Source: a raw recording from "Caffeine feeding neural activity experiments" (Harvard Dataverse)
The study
Five starved, tethered female Drosophila were imaged in 4-min trials before, during and after drinking sucrose alone (one fly), or sucrose with 8 mg/ml (one) or 40 mg/ml caffeine (three). Controls are pre-feeding trials and the sucrose-only fly; trials of one fly are repeated measures.

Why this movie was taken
It is the low-caffeine fly's feeding trial. Starved 21-23 h, the fly has the treadmill ball lowered and a glass needle offers 8 mg/ml caffeine + 8 mg/ml sucrose; ingestion times are not logged. Top left: two-photon cross-section of the cervical connective (axons between brain and nerve cord; giant fibres at dorsal midline), dorsal up (inferred), pan-neuronal GCaMP6f green (calcium), tdTomato magenta (anatomy), not motion-corrected. Top right: motion-corrected GCaMP dF/F: black 0 or less, blue 40%, red 100%, orange 200%, yellow 300%, white 400% or more; F0 from this trial's dim frames, background masked. Residual motion can mimic signal, mainly at edges. Bottom: synchronised side camera, head right, time-averaged, so moving legs blur. 243 frames, 0.986 s each, 0-239.5 s; each averages 16 scans. 0.48 µm/px across, about 0.5 vertically (inferred); side-view scale unknown.

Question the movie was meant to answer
Does calcium activity in connective axons change during the feeding trial, where and when, and how does it relate to the fly's visible behaviour?

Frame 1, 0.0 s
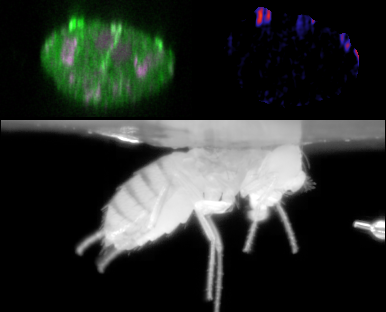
The fly's neck connective is the cable joining brain to nerve cord: descending axons carry commands to the leg, wing and abdominal motor circuits, and ascending axons report movement and body state back. When an axon fires, calcium enters it and GCaMP6f brightens; because each frame averages about one second, this movie shows sustained activity rather than single spikes. The two large dorsal profiles with little GCaMP signal are the giant fibres, which serve escape. Feeding could change this traffic quickly, through sugar and bitter taste and proboscis and leg movement, or more slowly, as sugar relieves starvation and absorbed caffeine acts on neurons; in flies its wake-promoting effect needs dopamine but not the known adenosine receptor (PMC4751479).

The fly has probably not fed yet: the needle is well ahead of the head. A rounded, pale knob below the head is probably the partly extended proboscis, so this starved fly is holding its mouthparts out before any food touches it. With the ball lowered the legs hang free, and their sharp outlines mean they barely moved during this second. Most of the connective is near baseline, but a dorsolateral axon cluster is about 100% above it, a band beside the giant fibres is mildly raised, and small patches light the opposite flank. The cluster is also bright in raw GCaMP, so probably truly active; the thin rim signal could be residual motion.

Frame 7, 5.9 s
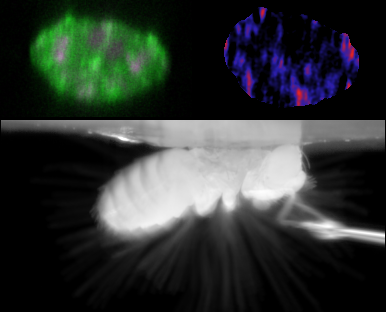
The fly switches from rest to vigorous leg movement, and connective traffic changes with it. The legs start sweeping between about 1 and 2 s, before the needle advances at 4 s, so needle contact cannot have triggered this bout. The dorsolateral cluster and midline band mostly fade as movement begins, in raw GCaMP too, which supports real activity and suggests these axons carry signals favoured at rest.

From about 3 s, many other axons rise mildly; by 5.9 s a ventral and a ventrolateral group and the opposite dorsolateral flank reach about 100%. Raw GCaMP over the whole connective is then about 15% above its level at rest. These are probably descending leg commands plus ascending movement feedback, which this section cannot separate. The connective has shifted sideways, so edge signals are less secure.

A foreleg meets the needle at 4.9 s and foreleg contact continues at 5.9 s, so tarsal sugar receptors could now be tasting the drop. The probable proboscis still protrudes at 4.9 s but is fading from view at 5.9 s, as the forelegs fold under the head. The fly therefore does not reach for the drop with its mouth, and caffeine is unlikely to explain this change.

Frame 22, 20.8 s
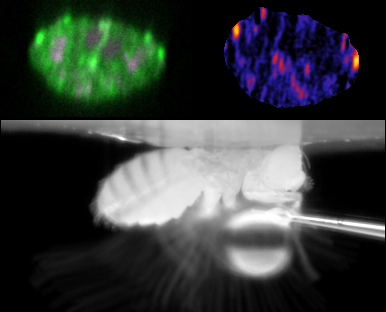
A distinct pair of lateral axon groups becomes strongly active, over and above the weaker movement-related rise. Between 5.9 and 7.9 s one group on each flank climbs to about 200-300% above baseline, and both are high again at 20.8 s. They match compact bright spots in raw GCaMP and look like a mirror pair once the connective's tilt is allowed for; tdTomato at these spots changes far less than GCaMP, so rim motion can explain only a small part. A central group near the midline also rises to about 100%, while the giant fibres stay near baseline.

The pair comes on as the abdomen lifts and straightens. When the abdomen curls down again at about 11-13 s the pair falls to roughly half, and it recovers as the abdomen swings up at 13.9 s. Leg movement continues throughout, so the pair may carry posture or a related sustained state rather than individual steps.

At 6.9-8.9 s blurred strokes beneath the head are mainly forelegs working at the needle, and the underside of the head shows no protruding proboscis at 10-13 s. A large drop hangs below the mouth by 20.8 s, but swallowing is not clear. The lateral onset, within about 3 s of first needle contact, is too early to credit absorbed caffeine.

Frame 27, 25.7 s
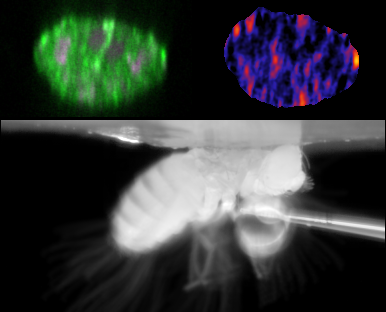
The fly makes a coordinated change of posture around the drop, and activity spreads through more of the connective. The abdomen begins curling downward at 23.8 s and stays flexed through 25.7 s while the legs keep sweeping. In the same second, ventral and ventrolateral axon groups brighten to about 100% or slightly more, and by 25.7 s a dorsal midline group beside the giant fibres joins them, also visible in raw GCaMP. These axons probably carry abdominal and leg commands or feedback, but bending could also pull on the connective, which shifts, so weaker streaks and rim signals are uncertain.

The lateral pair now diverges: one side falls to about 100-150% while its partner stays near 200%, so the two sides are not locked to a single shared state.

The drop moves and looks smaller from 22.8 s. A pale structure bridging head and drop may be the extended proboscis, but the loss seems too fast for swallowing alone; the legs probably dragged some away.

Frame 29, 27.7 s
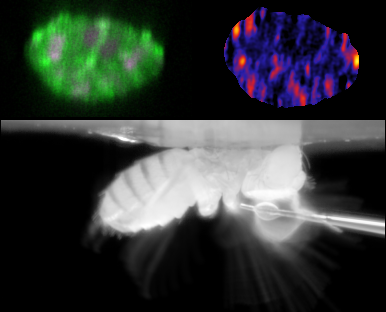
The fly releases its abdominal flexion and connective activity redistributes. The abdomen swings back up and straightens, mostly by 26.7 s and a little further by 27.7 s. The dorsal midline group beside the giant fibres fades over the same second and reaches near baseline by 27.7 s, its raw GCaMP dimming too. This weakens any idea of a lasting feeding signal there and fits a brief bending-related command or feedback, though one cycle cannot prove it and the connective shifts again.

A separate lateral group, ventral to the weaker member of the lateral pair, climbs to about 200% at 26.7 s and stays high, matching a bright raw spot. That weaker member also recovers to about 200%, so the pair's divergence was transient. These axons probably track the new posture, continuing leg movement or mouth contact. The ventral groups persist, so they do not simply follow abdominal flexion.

The drop presses against the underside of the head at 26.7 s, making tasting likely, but swallowing remains unproven.

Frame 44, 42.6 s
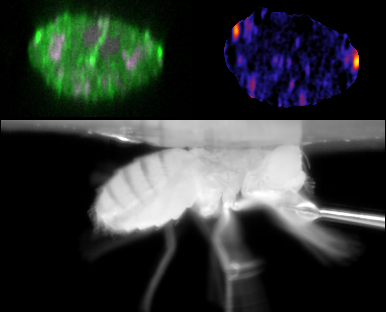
Traffic in the connective narrows toward the persistent lateral pair while several other axon groups quieten. The midline and central groups fade most between 29.7 and 36.6 s and the ventral group loses roughly half its signal, although the legs often sweep vigorously, so their activity does not simply scale with leg movement. The ventrolateral group holds on, rising again at 40.6 s. A group on one flank, dorsal to the pair, peaks near 29.7 s and fades within a second or two. The lateral group that appeared during abdominal straightening also drops, briefly returns at 39.6-40.6 s and fades again, so it is intermittent. Bleaching is unlikely to cause such a selective, partly reversible decline.

One member of the lateral pair stays near 300%, while its weaker partner drifts between about 150 and 250%, both matching compact raw GCaMP spots. Both are still high at 42.6 s, when a middle and a hind leg are held nearly still and mainly the forelegs sweep. This supports a sustained state, such as arousal or posture, rather than stepping.

The drop stays against the mouth region until 37.6 s without clearly shrinking, is pulled out of shape at 39.6 s and is mostly gone by 41.6 s. Legs probably removed much of it. Some drinking is possible, but the quietening cannot be assigned to sugar or caffeine.

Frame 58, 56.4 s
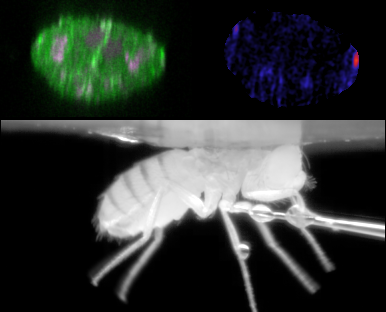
The fly shifts from continuous struggling to short movement bouts separated by pauses, and the lateral axon pair now rises and falls with them. The weaker member drops below 100% when the legs quieten at 44.5-45.5 s and partly recovers during sweeping at 47.5 s. It then fades by 49.5 s, although the forelegs are still moving. Both members are low by 52.5 s and rebound with vigorous movement at 54.4 s. At 56.4 s, with the legs nearly still, the stronger member falls to about 100% and its partner is only slightly raised, with raw GCaMP dimmer too. The pair may carry movement drive, feedback or arousal that fluctuates with bouts, with the two sides weighted differently.

As the legs quieten at 50.5 s, the dorsolateral cluster that was active at the start flares to about 100% and fades within two seconds. This again links it to lulls in movement.

The needle now lies beneath the head, and the stalk reaching down to it is a foreleg bent at its knee, its femur folded under the head; no proboscis is visible. Fluid clings to the needle where legs cross, and a droplet rides on one leg, so ingestion remains uncertain. Such quick, reversible changes do not suggest absorbed caffeine.

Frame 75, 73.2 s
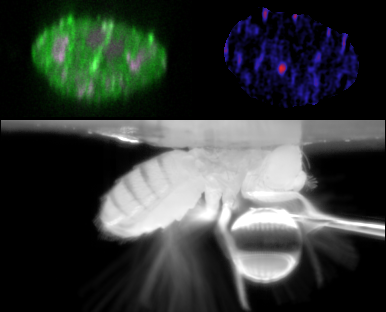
The fly settles into a long pause, then resumes struggling as a fresh drop is delivered, and different axons mark each phase. After a brief leg burst at 59.4 s, the legs stay mostly still through 70.3 s, apart from slight hind-leg movement, and the connective is near baseline by 62-65 s. At 67.3 s dorsolateral groups on both flanks flare during stillness, one to about 200%, with matching raw GCaMP spots; they largely fade by 70.3 s. The stronger one lies where the cluster was active at the start and at 50.5 s, but rest alone does not activate it, since most of this pause passes without it. Its flare follows the new drop, first visible at 66.3 s, within about a second, so sensory feedback or arousal is possible, but so is chance.

At 73.2 s vigorous sweeping returns with a central midline group near 100% and mild widespread activity. The lateral pair stays low here and at 59.4 s, so it does not accompany every bout; its earlier activity may reflect a passing state such as arousal or posture.

The drop grows beneath the head because it is being dispensed, and the foreleg still lies between mouth and needle, so drinking remains unproven.

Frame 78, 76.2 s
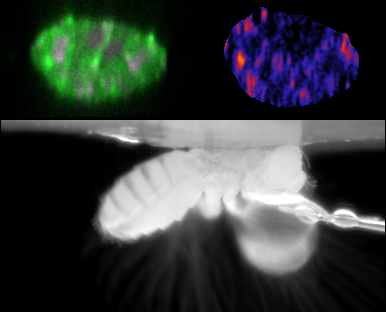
The fly's struggle intensifies, and the connective moves from a brief central signal to broader, mainly lateral activity. The central midline group fades by 74.2 s although some legs still sweep, so it does not track movement continuously. A middle leg that was held against the drop at 73.2 s joins the sweeping by 75.2 s, when the drop is shaken and blurred. In that same second, a lateral group on one flank rises, reaching about 200% at 76.2 s with a matching raw GCaMP spot. Ventrolateral, ventral and dorsolateral groups reach about 100%, while the giant fibres stay near baseline; the dorsolateral rim signals are less secure.

This lateral group is not a member of the persistent pair: it lies ventral to the pair's weaker member, where a group lit up during abdominal straightening at 26.7 s, and the pair itself reaches only about 50-100%. It is therefore probably tied to vigorous leg effort, leg load or contact with the drop rather than to the pair's slower state. The drop meets the underside of the head clearly only at 76.2 s, after the rise began, so mouth taste is an unlikely trigger. Swallowing is not visible.

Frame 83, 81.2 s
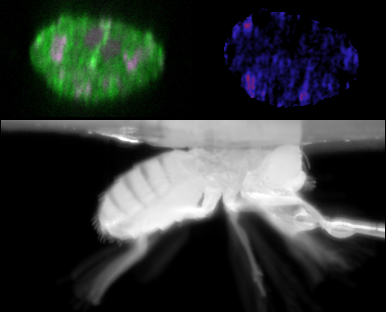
The fly winds down its struggle and most connective traffic subsides, but the axon groups switch off at different times. The lateral group that reached about 200% falls to about 100% by 77.2 s, to about half that by 79.2 s, and is near baseline by 81.2 s, its raw GCaMP spot dimming too. It begins falling while the legs still sweep and the drop still touches the head, so neither explains its level alone; a brief burst of arousal or effort is possible. The ventrolateral group and opposite dorsolateral flank last longer, weakening around 80-81 s as a middle leg and a hind leg slow into view. That timing suits leg drive or feedback, although the flank's rim signal is less secure.

The drop collapses mainly between 78.2 and 81.2 s, just as legs pass through it. This is probably too fast for swallowing alone, so legs likely carried much of it away. Some drinking is possible, but fading with the movement gives no sign of a caffeine effect.

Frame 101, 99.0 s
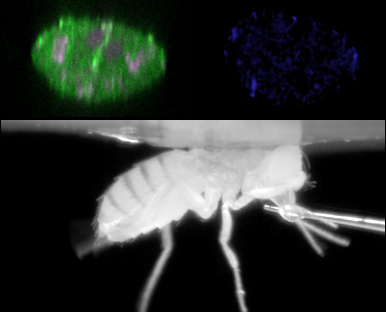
The fly keeps struggling in weaker bouts and then settles, while its connective stays close to baseline. Leg movement slows by 84.1 s, returns at 86.1 s, peaks again at 92-93 s when middle and forelegs sweep, and dwindles to slight hind-leg movement at 99.0 s. A small central midline group reaches about 100% at 86.1 s as sweeping resumes, as it did at 73.2 s, and halves within about two seconds; it is only mildly raised at 90.1 s and rises a little with the burst at 92.0 s, so it probably marks the start of an effort or its feedback rather than movement itself. The lateral pair returns weakly at 93.0 s, to about 100%, with the strongest sweep, then fades by 96.0 s; it sits at the rim, where residual motion could contribute.

The pair does not regain its earlier strength, and stillness at 99.0 s brings no rest-linked flare, again showing that rest alone is insufficient.

The forelegs rest across the needle, so their tarsi may touch the remaining bead. They obscure any proboscis, and the bead shows no clear sign of being drunk. Low activity now could reflect reduced effort or fatigue; it cannot be assigned to satiety or caffeine.

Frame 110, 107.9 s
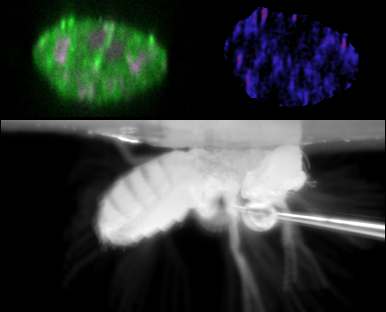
The fly pauses, receives another drop, then erupts into struggling, and its connective shifts from one small flickering group to mild, widespread traffic. During stillness, a dorsolateral axon group rises to about 70% at 101.9 s, matching a bright raw GCaMP spot, sinks back by 103.9 s and flares to about 100% at 105.9 s. It lies about 5 µm lateral to the cluster that flared at 67.3 s, which stays near baseline here, so these are different axons. The drop starts growing only around 102.9-103.9 s, after the first flicker, so drop delivery does not explain it. The group is also active once movement begins, so it is not exclusive to rest.

At 104.9 s the drop is large and touches the crossed forelegs, yet the legs stay still and most axons remain near baseline. By 106.9 s the legs sweep, the needle has moved back beneath the head, and many axons rise mildly together, raw GCaMP by about 10%, probably carrying leg commands and feedback. Drop contact, needle movement or internal drive could have triggered the bout. Patches on both flanks reach about 100% at 107.9 s, though motion may contribute. The drop persists, so drinking remains unproven.

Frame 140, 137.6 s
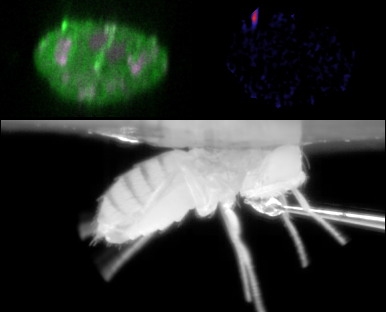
The fly alternates struggling and pausing, and the lateral axon pair outlasts movement by a second or two. A large drop lodges among the legs under the thorax at 108.9-111.8 s; as the fly kicks at it, the pair climbs to about 130-170%, then falls in the 112.8 s pause, when the drop is gone and most axons are near baseline. With renewed sweeping it rises again, peaking near 250% at 118.8-120.7 s while the abdomen is held straight. The legs fall mostly still at 121.7 s; the pair is still at about 170-190% at 122.7 s, but drops to roughly half its peak at 123.7 s and recovers only as sweeping returns. By 132.6 s it has faded although forelegs and middle legs still move. This fits a state that builds and decays around bouts, such as arousal or posture, better than leg drive itself, although rim position leaves some doubt. Central and ventrolateral groups rise with the sweeping.

With the legs nearly still, a single dorsolateral group flares to almost 200% at 136.6 s and remains above 100% at 137.6 s, matching a bright raw spot. It is the same lateral-lying group that flickered at 101.9 s, not the cluster of 67.3 s.

A replenished drop, clear of the head at 122.7 s, now bridges the needle and the head's underside or foreleg bases. Tasting is possible, but swallowing is not visible and a caffeine effect cannot be inferred.

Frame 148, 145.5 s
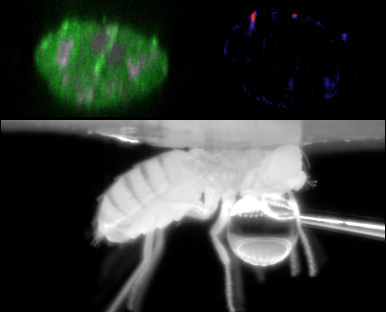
The fly stays almost still until a large drop arrives, while one dorsolateral axon group flares, lapses and flares again. The group stays at about 100-150% through 139.5 s, weakens from 140.5 s and is close to baseline at 142.5-143.5 s, then returns to about 100-140% at 144.5-145.5 s as the drop engulfs the mouth region. Taste or touch could have driven this second flare, but the first came without a new drop, so fluid is not required. Its bright raw GCaMP spot supports real calcium.

Fluid beneath the head shrinks by 140.5-142.5 s with no leg sweeping through it, exposing a pale structure above the bead. It lies where the mouthparts protruded at the start, so it is probably the proboscis touching the bead. This is the best hint of drinking so far, although the needle is also lowered, which could have stretched and redistributed the fluid.

Leg movement begins clearly only at 145.5 s, with the hind legs swinging and the middle legs flexing. A few ventrolateral axons rise faintly, perhaps reflecting preparation or posture. Most axons stay near baseline, so drop contact alone does not recruit widespread traffic.

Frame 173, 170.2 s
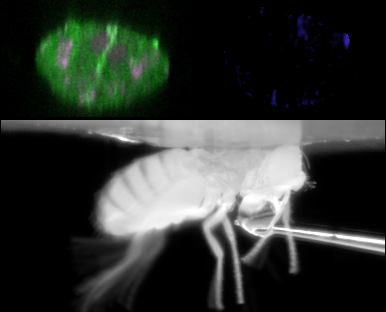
The fly holds unusually still with the drop against its mouth region, and most of the connective falls silent. After the brief leg movement, the dorsolateral group is back at baseline by 149.4 s and stays there, so neither rest nor continued drop contact is enough to sustain it. A tiny dorsal spot at about 200% is mostly gone by 153.4 s; its rim position makes it doubtful. From then to 166.3 s there is only slight foreleg movement and a weak, fluctuating lateral signal on one flank. Raw GCaMP is also at its lowest of the trial, so this is true quiet, although small rises could be hidden because it lies below the trial's baseline.

Much of the drop vanishes by 149.4 s, too fast for swallowing alone; it then narrows only slightly through 166.3 s. From about 155 s a pale, rounded body sits inside the drop under the head, where the mouthparts protruded at the start, so the proboscis is probably extended into the fluid. The stillness suits feeding, but any intake is slow and could not be separated from evaporation.

By 170.2 s the hind legs sweep and the abdomen shifts. A midline group beside the giant fibres rises faintly, probably reflecting abdominal or leg drive or feedback, as during the earlier bend. The drop shrinks and deforms again. Such quiet traffic gives no sign of caffeine-driven excitation.

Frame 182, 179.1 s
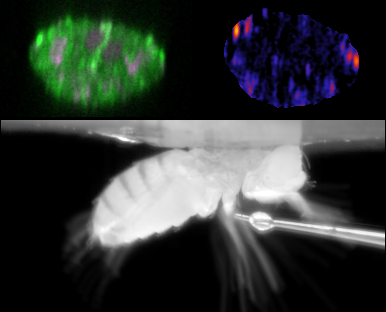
The fly escalates from hind-leg movement to an all-leg struggle, recruiting much of the connective. While mainly the hind legs sweep at 173.2 s, raw GCaMP over the connective is only about 4% above its preceding quiet level, but it is about 10-15% higher in the broader bursts at 171.2 and 175.2 s. The resting signal had sunk below the trial's baseline, so dF/F hides these rises and the connective is less silent than it looks. The midline group fades meanwhile, weakening its suggested link to hind-leg drive. At 176.2 s many axons rise above baseline and a ventrolateral group exceeds 100%, fitting leg commands plus feedback.

The lateral pair follows later, just below 100% at 178.1 s and about 200% or more at 179.1 s, with bright raw GCaMP spots. It comes on as the flexed abdomen straightens and the fly loses the drop, so posture or arousal could drive it; continued mouth contact is not required.

The fluid thins into a column by 174-176 s. At 177.2 s a pale stalk, probably the extended proboscis with a neck of fluid, still reaches from the mouth to the bead; by 178.1 s it has withdrawn. In other flies, tasting sucrose makes the rostrum lift and then the haustellum and labella extend (PMC5315463), so this posture suits feeding. Swallowing cannot be seen, legs may also have removed fluid, and this surge cannot be assigned to caffeine.

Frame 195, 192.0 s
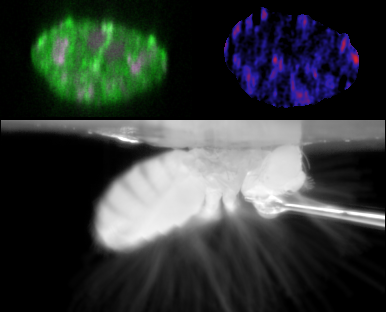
The fly swaps a long-lasting lateral signal for broad traffic as a new drop reaches its mouth region and it struggles hard. The lateral pair stays near 200-300% until 186.1 s, even at 183-184 s when the middle legs are held nearly still, then falls to below 100% by 188.0-189.0 s while legs keep sweeping. The raw GCaMP spots dim too. Its decline begins as the abdomen dips at 186.1 s, and it stays low, at about 100%, in the all-leg struggle at 192.0 s, when the abdomen is flexed. That fits a posture or slower arousal state better than leg effort.

The drop enlarges by 188.0 s, but meets the head only between 190.0 and 192.0 s. Over that same step the abdomen flexes and many axons rise mildly, with central, ventral and dorsal midline groups raised by about 50-100%, probably leg and abdominal commands plus feedback, though motion may add to the weak signal. Taste, touch or needle movement could have triggered this bout. The giant fibres stay near baseline, swallowing is not visible, and such a fast change needs no caffeine explanation.

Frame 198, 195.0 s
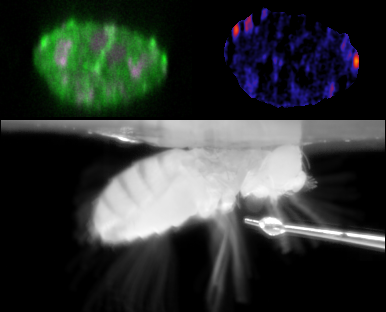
The fly's broad burst of connective traffic subsides as it loses contact with the drop, while the persistent lateral axon pair switches back on. Ventral, ventrolateral and central groups still reach about 100% at 193.0 s as the needle is lowered, then fade to mildly raised or baseline by 195.0 s. Legs still sweep, though less widely, and the abdomen straightens by 194.0 s, which suits reduced leg and abdominal drive or feedback. The dorsal midline group has already faded at 193.0 s, before the abdomen straightens, so it does not simply encode flexed posture.

The lateral pair reaches about 200% by 194.0 s and holds, with bright raw GCaMP spots, although both lie at the rim. As near 179 s, it rises just as the abdomen straightens and the drop separates from the head, so posture, loss of contact or arousal could contribute; the timing alone cannot separate them.

A pale rounded structure protrudes beneath the head at 194.0 s, where the mouthparts were seen at the start, and is only faint at 195.0 s. It is probably the proboscis extended toward the lost drop and then withdrawn. Swallowing is not visible, and nothing here requires caffeine.

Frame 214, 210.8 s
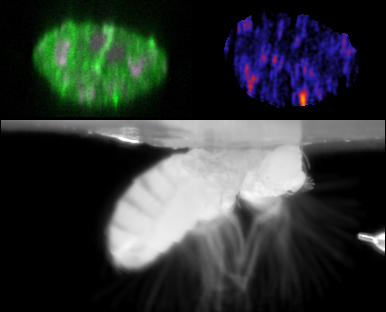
The fly builds to a vigorous all-leg struggle, recruiting ventral and ventrolateral axons as the lateral pair falls silent. The pair is near baseline by 197.9 s despite continued sweeping, again as the abdomen flexes, so its latest reactivation was brief. Other groups then rise by 199.9 s as the hind legs begin swinging up behind the abdomen. Ventrolateral and ventral groups stay near 100% or above through 207.8 s, along with flank spots slightly dorsal to the pair, fitting leg drive plus feedback.

The needle starts to withdraw around 203.9 s and is well clear of the head by about 208 s, so its removal did not start this activity, although the ventral group roughly doubles during and after the withdrawal. By 210.8 s the abdomen is strongly flexed and the ventral group reaches about 200%, with a bright raw GCaMP spot, while the flank signals weaken. This could be abdominal command or feedback, but the group was already active with the abdomen straighter, and motion may contribute at the rim. The dorsal midline group stays only mildly raised, weakening its link to bending.

The bead leaves with the needle and no swallowing is visible. Movement explains this traffic without invoking caffeine.

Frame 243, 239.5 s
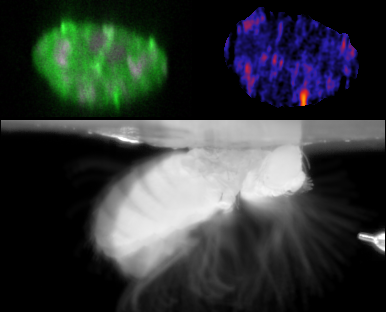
The fly keeps up a vigorous all-leg struggle after the needle is withdrawn, and its ventral axon group stays active throughout. The group holds near 200-300%, with a bright raw GCaMP spot, while the abdomen straightens at 215.7 s, flexes again by 234.6 s and swings within the last second. This weakens my suggestion that it signals abdominal flexion; it more likely carries sustained leg drive, feedback or struggle-related arousal, though its rim position leaves some doubt.

Small central groups stay near 100%, while ventrolateral and flank signals fluctuate. Broader traffic dips at 225.6 s despite continued sweeping. The strong lateral pair does not return, and the giant fibres stay near baseline.

Across the trial, axon groups rise and fall separately, linked only partly to movement, rest or drop contact. This late activity leaves more time for absorbed caffeine to contribute, but drinking remains unproven, and similar struggling began before needle contact.

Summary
The neck connective carries descending commands to leg and abdominal circuits and ascending reports of movement and body state; GCaMP6f shows their activity averaged over about a second. At rest (0.0 s) a dorsolateral axon cluster was active and the mouthparts were probably already held out. Once the fly struggled, that cluster faded and ventral, ventrolateral and flank groups rose (3-6 s), probably as leg drive plus feedback. A lateral pair then reached 200-300% by 7.9 s, and was still high at 42.6 s. From about 44 s, struggling broke into bouts and pauses, with the connective near baseline at 62-65 and 99.0 s. The lateral pair returned at intervals (110-131, 178-187, 194-195 s). With the drop at the mouth, and the proboscis probably in it, the fly held nearly still and its axons were mostly quiet (149-166 s). The needle withdrew from about 204 s; vigorous struggling continued, with a ventral group near 200% from 210.8 to 239.5 s. The giant fibres stayed near baseline, and swallowing was never clearly seen.

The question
The movie answers partly. Calcium activity clearly changes, in separate axon groups at separate times. Average connective activity follows leg movement closely (rank correlation about 0.8 with leg blur), as do the ventral and midline groups, and tdTomato varies by only about 3%, so this is mostly real calcium. Some groups depart from it: the lateral pair tracks movement only weakly (about 0.4) and fades over 2-3 s after the legs stop at 121.7 s, and two neighbouring dorsolateral groups flare during stillness (67.3; 136.6-145.5 s). In other work many ascending neurons likewise signal states such as walking, rest or proboscis extension rather than single leg movements (PMC10076225). Drop contact alone recruits little (104.9, 149-166 s). The sucrose-only fly, walking on the ball, shows a similar link between movement and connective activity, so caffeine is not needed to explain it. Command cannot be separated from feedback, rim signals may include motion, and unlogged ingestion in one fly leaves sugar or caffeine effects unresolved; movement-linked activity began before needle contact.

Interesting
1. The lateral pair is usually on when the abdomen is straight and off when it is flexed: among moving frames it exceeds 100% in about 80% of those with the straightest abdomen and 10-15% of those with the most flexed. It may carry posture or arousal. I am fairly confident the activity is real, but not of its meaning, since the posture link was weak in the same fly 25 min later. Imaging sparse driver lines for candidate neurons with abdomen and leg tracking, then silencing or activating them, would test this.

2. At 170-175 s hind-leg movement raises raw GCaMP by only about 4%, and all-leg movement by about 15%, so connective traffic may grow with the number of legs recruited while nerve-cord circuits do much of the hind-leg work. Confidence is low, since the baseline had drifted and sparse firing could be missed. Faster imaging, and hind-leg kinematics after cutting the connective, would test it.

3. A ventral group stays strongly active after the needle withdraws, through changes in abdominal posture. It could reflect leg drive, feedback or a delayed internal change; confidence in any cause is low. In the same fly 25 min later it stays below about 60%, though each trial has its own baseline. Longer recordings comparing matched struggling before feeding, after sucrose alone and after caffeine, with dyed food to measure intake, would separate these.

